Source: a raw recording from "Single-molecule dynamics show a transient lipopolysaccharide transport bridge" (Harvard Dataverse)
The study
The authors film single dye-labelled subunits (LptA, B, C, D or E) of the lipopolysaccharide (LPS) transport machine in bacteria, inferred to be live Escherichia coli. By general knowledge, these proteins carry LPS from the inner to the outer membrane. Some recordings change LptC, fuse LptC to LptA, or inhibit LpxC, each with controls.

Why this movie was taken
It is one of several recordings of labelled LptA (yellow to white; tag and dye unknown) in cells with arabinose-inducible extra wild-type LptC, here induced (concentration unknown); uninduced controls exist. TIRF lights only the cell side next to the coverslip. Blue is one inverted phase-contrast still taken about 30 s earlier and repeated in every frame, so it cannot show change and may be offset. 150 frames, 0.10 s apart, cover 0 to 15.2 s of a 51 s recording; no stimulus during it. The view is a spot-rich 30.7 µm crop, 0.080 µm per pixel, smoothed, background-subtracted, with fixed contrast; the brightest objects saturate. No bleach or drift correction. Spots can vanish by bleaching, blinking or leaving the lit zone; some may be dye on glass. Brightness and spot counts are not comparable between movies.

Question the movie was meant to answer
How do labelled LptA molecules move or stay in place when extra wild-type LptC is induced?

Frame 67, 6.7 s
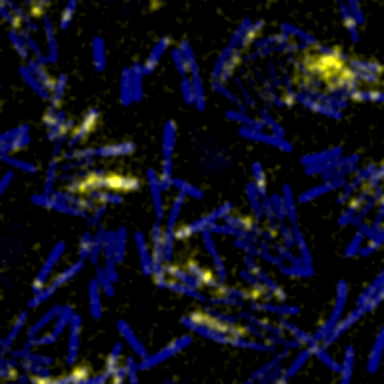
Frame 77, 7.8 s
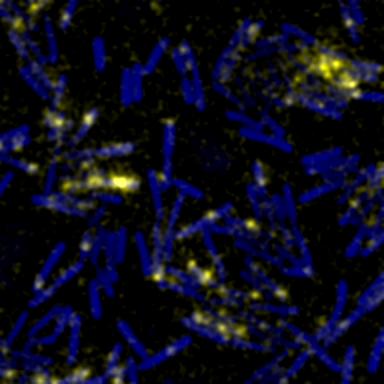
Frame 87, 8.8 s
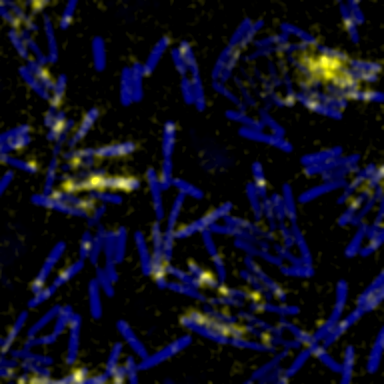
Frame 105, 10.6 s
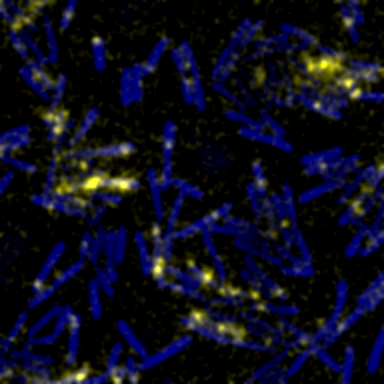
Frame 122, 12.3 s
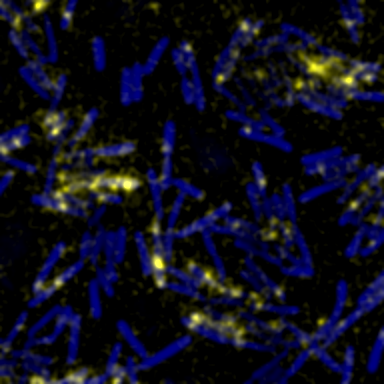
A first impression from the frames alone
One LptA spot glides about 2 µm along the cell at constant speed, spanning the upper segment and stopping near its end. Seen: the spot leaves the upper pole and moves down the cell axis. In every contact-sheet frame from 8.2 to 11.2 s its position falls close to a straight line in time, at about 0.6 µm/s (estimated by eye, agreeing with the notes). It shows no visible reversal. New relative to the notes: the phase outline is wider in the upper part of this rod, and the travel covers nearly that part's whole length, fading near where it narrows. Established: membrane diffusion could cover this distance but should scatter and reverse, and no known Lpt step moves LptA along the cell. Inference: candidates are LptA coupled to something that moves directionally, labelled material dragged along the outer surface, a moving surface appendage, or a rare straight-looking diffusive path. The apparent stop could be a septum or cell-cell junction. It is one spot, chosen because it stood out.

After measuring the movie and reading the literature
One LptA spot drifts straight down a cell
One fluorescent spot of a lipopolysaccharide-transport protein, out of about 210 tracked in six movies, moved almost straight along a bacterium for 2.15 micrometres in 3.5 seconds; ordinary diffusion would rarely do this, but it happened once and its cause was not tested.

The tests that would show a cause could not be run: there are no untagged dye-treated, fixed or energy-depleted cells, no phase images during the film, and only 15 of 51 s. What follows is a confirmed movement with an untested mechanism.

Seen: in one upright rod a single labelled-LptA spot travels from the free pole towards a narrowing of the cell. Fitted in 35 of 35 frames (77-111), it covers 2.15 um at 0.62 um/s; a straight line explains 98.7% of its axial position, with scatter 0.074 um, close to localisation error. It is 1 of 210 scored tracks, 0 of 137 in the five other movies, induced or not.

Several measurements speak against a simple glide. The spot was there from the first frame, wandering in the upper 1.2 um with one-second legs as fast as the run, in both directions. The run's speed varies from 0.22 to 0.73 um/s with a stall near frames 93-97. A spot seen afterwards moves partly back.

Other measurements speak against simple diffusion. Across the cell the spot diffuses at about 0.05 um2/s, yet along it there is almost no scatter about the moving mean. I simulated all 223 long tracks of the six movies 60 times with their own lengths and diffusion coefficients: 0 of 60 sets reached the observed score of 27.5; the median best was 14.0, close to the real runner-up, 13.0. Chance within these movies is therefore below about 5%. Faster, unconfined diffusion (D=0.3) would allow about 18%, but no measurement supports that D here. A larger scan for striking events would also raise it (inference).

The raw-data handling could not have made the run: the field did not drift, frames are distinct, noise is nearly uncorrelated between frames, and side projection does not create motion along the axis. Cropping and excerpting do limit the count, and the one earlier phase still leaves cell movement only disfavoured.

The nearest paper opened tracks E. coli cell-wall enzymes moving round the cell at 10-40 nm/s; Pal reaches septa by slow diffusion and capture. Axial motors are known in gliding bacteria (abstracts). What is left as new is one unexplained axial run of an LptA spot.

I keep a rare straight diffusive excursion as the single likeliest account (40%), chiefly because no motor is known and the path is otherwise back-and-forth; persistent transport follows (28%), then dragged surface material (17%). The source paper could not be opened.

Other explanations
1) Genuinely directed or strongly persistent axial movement of LptA in the envelope, about 28%. FOR: ballistic axial MSD; 0 of 60 null sets; little axial diffusion about the moving mean (P of a residual this small, given drift plus D=0.05, 0.0015-0.004). AGAINST: one event, uneven speed, reversals before, possible reversal after, no known motor; PBP2/MreB movement is circumferential at about 10-40 nm/s. 
2) Not LptA in its normal place: dyed debris, vesicle or appendage dragged along the surface, about 17%. FOR: allows persistent motion; no untagged dye control available. AGAINST: keeps to the outline all film, turns at the pole, ordinary spot size. 
3) The cell slid or rolled and carried the spot, about 8%. FOR: one phase still, taken 30 s earlier. AGAINST: spot keeps to the outline, foot spot fixed (it may be on glass or another cell), faint glow at the same rows after the run (2.1+/-0.8, 2.1+/-0.9, 3.5+/-0.9), but that test is weak because near the pole during frames 100-111 the glow was not above background (0.3+/-1.2, 1.4+/-1.4). 
4) Hand-over between molecules, about 5%: no jumps, steady width. 
5) Stage drift, repeated frames, temporal smoothing: excluded, under 1%. About 1% unassigned.

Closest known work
Nearest opened: PMC7089770 (passages), PBP2/MreB single-molecule tracking in E. coli, with directed motion from quadratic MSD. Same: a directed envelope molecule in E. coli. Different: circumferential at about 10-40 nm/s and repeated over many molecules; here axial, about 620 nm/s, once. What is left as new is a single unexplained axial run of an LptA spot. 
PMC7066135 (passages): Pal reaches the septum by slow diffusion (median about 0.004 um2/s) and capture, no gliding. 
PMC5147803 (passages): FepA and TonB, confined diffusion. 
PMC13056362 (passages): aTrack, a method for testing directed motion; not this biology. 
PMC13742822 (opened, no matching passage): Lpt structure. 
PMC9870892, PMC8986121, PMC9120999 (not opened, abstracts): motor-driven movement along the cell in gliding bacteria.

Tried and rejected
Rejected: stage drift, duplicate frames, saturation, temporal smoothing, strictly constant speed. Helical path: no regular sideways period by eye in the fitted positions, no formal test. No repeat in five other movies. Cell-sliding glow test weak. Literature: no axial transport of an envelope protein in E. coli found. Could not be run: remaining 36 s, the full field, other replicates, untagged dye-treated cells, fixed cells, energy depletion, live phase imaging.

